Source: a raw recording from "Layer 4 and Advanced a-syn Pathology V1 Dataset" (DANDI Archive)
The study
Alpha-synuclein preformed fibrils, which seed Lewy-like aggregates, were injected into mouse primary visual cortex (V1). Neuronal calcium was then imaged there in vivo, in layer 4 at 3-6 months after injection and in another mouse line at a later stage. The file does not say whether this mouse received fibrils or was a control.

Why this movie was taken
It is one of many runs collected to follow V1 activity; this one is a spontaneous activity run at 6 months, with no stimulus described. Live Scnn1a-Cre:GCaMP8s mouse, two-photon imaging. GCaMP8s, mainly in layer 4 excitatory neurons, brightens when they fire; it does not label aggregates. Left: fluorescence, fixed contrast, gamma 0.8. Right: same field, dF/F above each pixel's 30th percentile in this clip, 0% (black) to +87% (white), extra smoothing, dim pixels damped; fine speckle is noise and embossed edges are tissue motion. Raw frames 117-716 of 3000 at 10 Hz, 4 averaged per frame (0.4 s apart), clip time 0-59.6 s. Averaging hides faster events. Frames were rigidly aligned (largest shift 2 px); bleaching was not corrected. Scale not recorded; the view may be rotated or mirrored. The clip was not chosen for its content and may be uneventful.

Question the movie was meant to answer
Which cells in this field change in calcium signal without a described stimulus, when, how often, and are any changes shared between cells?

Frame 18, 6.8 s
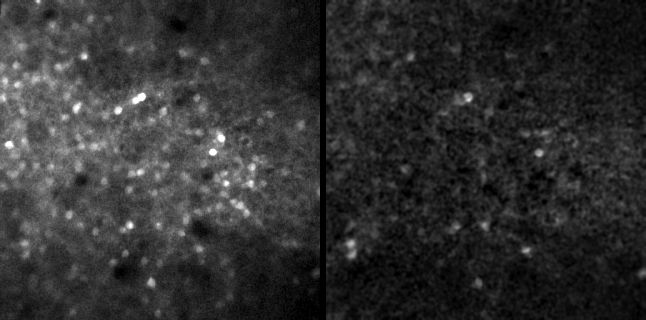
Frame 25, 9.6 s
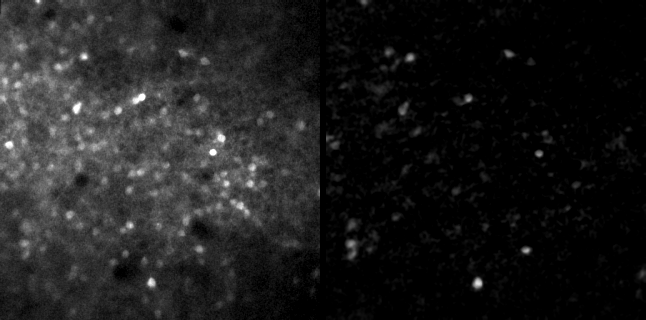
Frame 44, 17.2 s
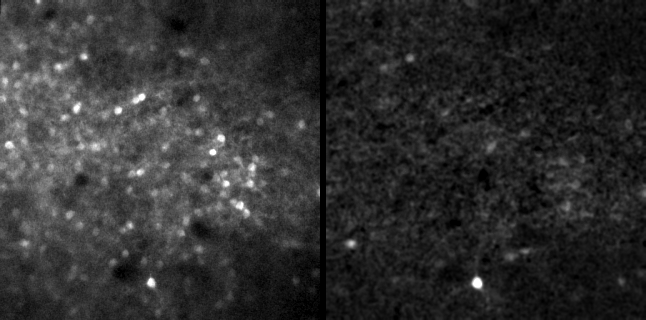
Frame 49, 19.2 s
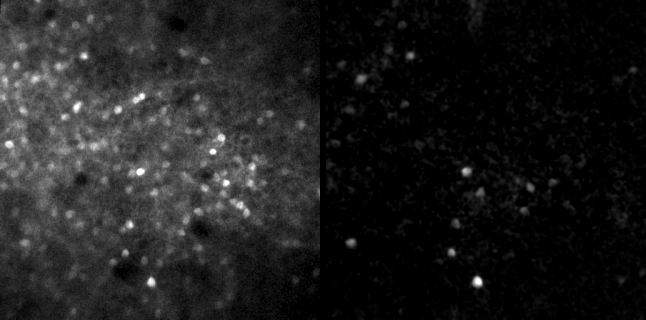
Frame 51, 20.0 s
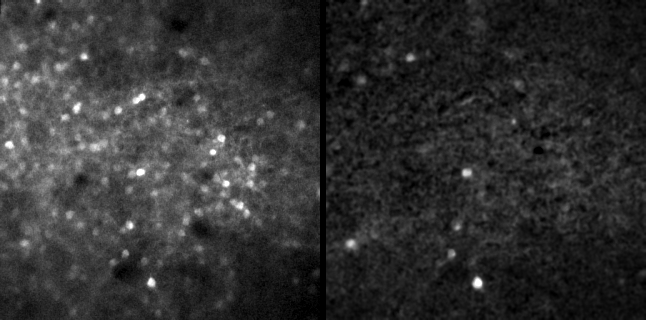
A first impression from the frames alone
A small column of layer 4 cells appears to be re-recruited three times, near 4.8, 25.2 and 45.6 s. Seen: the dominant soma and its upper neighbour, with a fainter companion, are raised at 4.8 s. The dominant soma and neighbour return strongly at 24.4-25.2 s, and the topmost soma follows by 25.6 s. At 45.6 s the dominant soma is intense, with weaker signals at the neighbour and topmost positions. My notes treated these as separate events. At 24-26 s activity moves up the column, then the lower cells stop before the topmost one. Inference: this may be a recurring local ensemble with shared thalamic input or recurrent coupling. Three events about 20 s apart may be chance, the topmost cell is not clear at 4.8 s, and a steadily bright soma touching the dominant one could give false edges when the tissue slips.

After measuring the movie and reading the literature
Neighbouring cortex cells overlap; a repeating group is unproven
Four nearby cells in mouse visual cortex brightened together clearly once, and three of the four did so at least once more, but in a one-minute clip such an overlap can be found by chance among many possible groups.

The test this claim needs, cells fixed in advance and followed over all 3000 frames, could not be run. Only one minute, averaged to 0.4 s, was available, and the cells were picked because they coincided.

The first reader saw a column of layer 4 cells in mouse visual cortex light up together three times. I measured the dominant cell (D), its neighbour (N), the topmost cell (T) and a faint companion (C). Their signals are genuine: soma-shaped, lasting seconds, with sub-pixel tissue movement.

Of the three proposed events, one is a joint onset of all four cells, at 24.3-25.3 s. At 44.5-45 s T, D and C start together and N is marginal. At 4.8 s the onsets are spread over almost four seconds and T is silent. The reader missed that N fires at 32 s without a joint onset of the others, and that C, T and N rise near 54-55.5 s during the largest field-wide rise. The order changes between episodes, and the 20 s spacing depends on which ones are counted.

Is this more than chance? Taken alone, yes: three or more of the four are up together for 27 frames where independent time shifts give 12 (p 0.002), and three pairs stay correlated when the 25 s event is removed. Two considerations weaken it. Removing the field-wide signal leaves p about 0.06. And when every cell in the field is shifted independently, 6-8 of 12 surrogate fields still contain a compact group of four this strong among only 150 drawn. A group found by looking can therefore be this good by accident. D and C also correlate more strongly with a cell over 130 px away than with each other. My first onset test was insensitive (power about 0.2) and its detector missed C and N at 45 s; a more sensitive one gives p 0.035-0.052 at the tightest window, and mostly no excess at wider ones.

A second run of the same mouse covers the region, but these somata cannot be found in it. No movie of five shows a significant excess of compact groups over shuffled positions.

I infer ordinary sustained spontaneous firing with partial overlap, shared fluctuations and some local correlation. A recurring ensemble remains possible. Its cause, thalamic or recurrent, is untested, and without injection status nothing can be said about alpha-synuclein. The record reports no such analysis. The nearest paper opened, PMC8376248, already establishes spontaneous ensembles in layer 2/3 of this area; only the layer and compact arrangement would be new.

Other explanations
Local recurring ensemble with shared thalamic or recurrent drive, about 20%. For: 4 of 4 cells in event 2, D, T and C within 0.4 s in event 3, nominal p 0.002 overlap, correlations without event 2. Against: selection, p about 0.06 after global removal, no joint onset in event 1, variable order, distant best partners. Cause untested: there is no thalamic or synaptic measurement.
Field-wide state change as sole cause, about 7%, contributory beyond that. For: onsets are raised at 24-25 and 54-55 s; 24 cells are up at 26.4 and at 44.8 s and 41 at 55.2 s; removing the global signal weakens the overlap. Against: only 12 and 14 cells up at 25.2 and 45.6 s; D-C and N-T correlations survive global regression. No behaviour recorded.
Motion or bleed-through, about 3%. For: C touches S, and both rise in event 1. Against: in event 3 C rises while S falls in a joint footprint fit; sub-pixel motion, quiet cell-free spot, distinct N and D courses. The fit is crude for D because of saturation.
Fibril effect: untestable, injection status unknown.

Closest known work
Nearest: PMC8376248 (opened at passages): spontaneous and evoked ensembles in mouse visual cortex, defined by coactivation above circular shifts. Same area, kind of claim and null. Differs: layer 2/3, awake, 5-min sessions over weeks, no fibrils; shuffled data still gave some stable ensembles (0.8 v 2.8). Left as new: only layer 4 and the compact arrangement, both unproven here.
PMC4338011 (opened at passages): spontaneous pair correlation in mouse V1 is highest for nearby cells. Differs: OGB dye, layer 2/3, awake v isoflurane.
PMC5027246 (opened at passages): ongoing correlation of nearby layer 4 cells depends on recurrent cortical activity, not thalamus. Differs: barrel cortex, intracellular. Speaks against the thalamic half of the inference.
PMC8643497 (opened at passages): fibril-seeded somatosensory cortex, more spontaneous activity; pair correlation raised in whisking, unchanged when stationary. Differs: area, layer 2/3, striatal injection, known groups.

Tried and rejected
Decisive test not possible: pre-registered cells over all 3000 raw 10 Hz frames; only 600 are in this clip, averaged by 4.
Processing: single plane, so no projection. Averaging limits timing to 0.4 s and could merge close onsets, but cannot make multi-second plateaus. The 87% display ceiling clips T and D. The excerpt and the reader's choice of cells can produce apparent recurrence; that is the main worry.
Withdrawn: 'excess local coincidence in 5 of 5 movies'. It used time shifts that ignore field-wide rises; against shuffled positions no movie is significant (p 0.311, 0.066, 0.115, 0.295, 0.098; compact is above shuffled in 5 of 5 by mean). Within the main movie compact groups are as strong as the column more often than groups drawn anywhere (8-9% v 4%), and residual r is 0.11 at 10-30 px and about 0 beyond.
Same cells in rec_16238935: region matches (NCC 0.64 v 0.39), somata do not; 14 usable ROIs give no reproducible pair correlation (r 0.08). Three pairs there have nominal p<0.01 (D-T, D-C, N-C) but come from near-noise traces of unmatched cells and are not used.
rec_16238917: no reliable alignment.
First onset test: planted three-event groups detected only about 20% of the time, so its null says little. Only 12 surrogate fields were run in a check, so those fractions are rough.
rec_16239075 (visual stimulation) was not opened.

